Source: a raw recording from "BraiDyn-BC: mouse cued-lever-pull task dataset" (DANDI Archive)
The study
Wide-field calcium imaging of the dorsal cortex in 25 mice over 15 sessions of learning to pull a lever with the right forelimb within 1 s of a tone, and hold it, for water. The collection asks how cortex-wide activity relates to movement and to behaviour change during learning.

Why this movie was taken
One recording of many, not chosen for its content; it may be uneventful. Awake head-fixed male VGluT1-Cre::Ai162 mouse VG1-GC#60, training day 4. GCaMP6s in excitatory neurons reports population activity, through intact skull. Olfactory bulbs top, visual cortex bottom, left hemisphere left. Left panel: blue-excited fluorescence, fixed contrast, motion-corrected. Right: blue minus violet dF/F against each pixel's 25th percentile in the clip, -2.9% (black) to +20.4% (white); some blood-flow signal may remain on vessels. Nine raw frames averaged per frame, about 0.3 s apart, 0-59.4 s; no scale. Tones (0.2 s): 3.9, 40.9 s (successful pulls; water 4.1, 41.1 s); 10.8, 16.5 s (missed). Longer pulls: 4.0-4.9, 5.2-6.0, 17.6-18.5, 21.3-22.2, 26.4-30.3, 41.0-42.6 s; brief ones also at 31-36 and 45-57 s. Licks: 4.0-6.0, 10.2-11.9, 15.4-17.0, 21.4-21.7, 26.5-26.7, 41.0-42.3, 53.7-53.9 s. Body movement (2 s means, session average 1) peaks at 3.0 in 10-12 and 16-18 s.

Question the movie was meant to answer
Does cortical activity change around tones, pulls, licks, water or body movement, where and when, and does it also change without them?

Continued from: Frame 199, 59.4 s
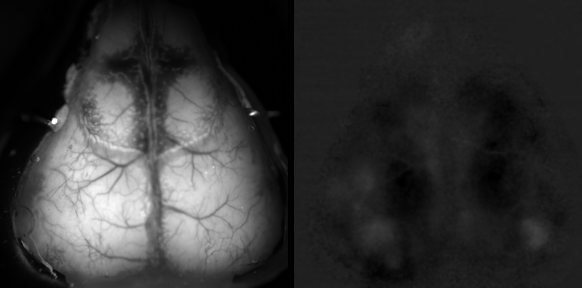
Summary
In this awake mouse, excitatory neurons of the dorsal cortex moved between a sensorimotor-active state, when the animal moved, and a quieter state in which visual or midline areas often led. GCaMP6s pooled their firing and smeared it over about a second.

Visual cortex fired on both sides at 0.6 and 2.4-3.9 s while the mouse was still and sensorimotor cortex quieted. Frontal and somatosensory neurons then switched on bilaterally with pulling, licking or body movement (4.2, 10-12, 15.6-18, 21.6-22.2, 26.4-27.3, 41.1-42.6 and 54 s), and with brief untoned, unlicked pulls at 45 and 49 s; very brief pulls at 31.1 and 56.7 s gave only about 3%, and one at 55.0 s gave no rise.

A left anterolateral focus, probably right-forelimb cortex, stood out at 18.0, 21.9, 41.4 and, less, at 26.7 and 54 s, within a largely bilateral response. Frontal cortex usually quieted before somatosensory cortex (19.5 s). Visual bouts mostly came when sensorimotor cortex was low, but the two also rose together (6.6, 12.6, 16.2 and 36.3 s). The clip ended quiet, with two mirrored lateral visual foci.

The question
The movie answers this partly. Sensorimotor activity clearly changes around pulls, licks and movement, within about 0.5 s (4.2, 11.1, 26.7-27.3 and 41.1-42.6 s). It follows recorded body movement closely: over 2 s means the rank correlation is about 0.8, against at most 0.25 when the two are shifted in time. The right-sided surge at 6.3 s, without pull or lick, also fell in a period of raised movement (1.7).

Activity also changes without listed events and with little movement, mainly in visual cortex (0.6-3.9, 51.3 and 58.2 s), with a weak left-led somatosensory rise at 24.6 s.

No separate tone response is shown: pulls, licks and water closely followed the successful tones, and sensorimotor activity preceded both missed tones. Water cannot be separated from licking. Similar responses to untoned pulls show that neither tone nor water is required. Brain movement (sinus-edge flare at 41.4 s) and residual blood signal limit fine timing, and one clip cannot address learning.

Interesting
1. The left focus is lost during the long untoned hold (by 28.5 s), when the body is almost still, but stays near its peak to the end of the rewarded hold (42.3 s). Forelimb cortex may reflect ongoing limb and body movement more than lever position. I am unsure, from two pulls. Aligning many pulls to onset and release, with lever force, limb video and mapping of forelimb cortex, would test it.

2. Visual bouts can favour one hemisphere (right at 47.4 and 55.2 s, left at 51.3 s), and many, but not all, occur when sensorimotor cortex is quiet; over the whole clip the two do not alternate reliably. Behavioural state could set when visual cortex fires, and local input which side. I am fairly sure of the asymmetry, unsure of the cause. Recording pupil, eyes and face in darkness, with better haemodynamic correction, would help.

3. The olfactory bulbs brighten around several movement bouts but can outlast them (55.2 s), stay low at 41.4 s, then surge by 42.9 s. Sniffing may be partly independent of pulling. I am unsure, because respiration was not given and blood volume may contribute. Measuring respiration alongside bulb signals, with airflow blocked in one nostril, would test it.

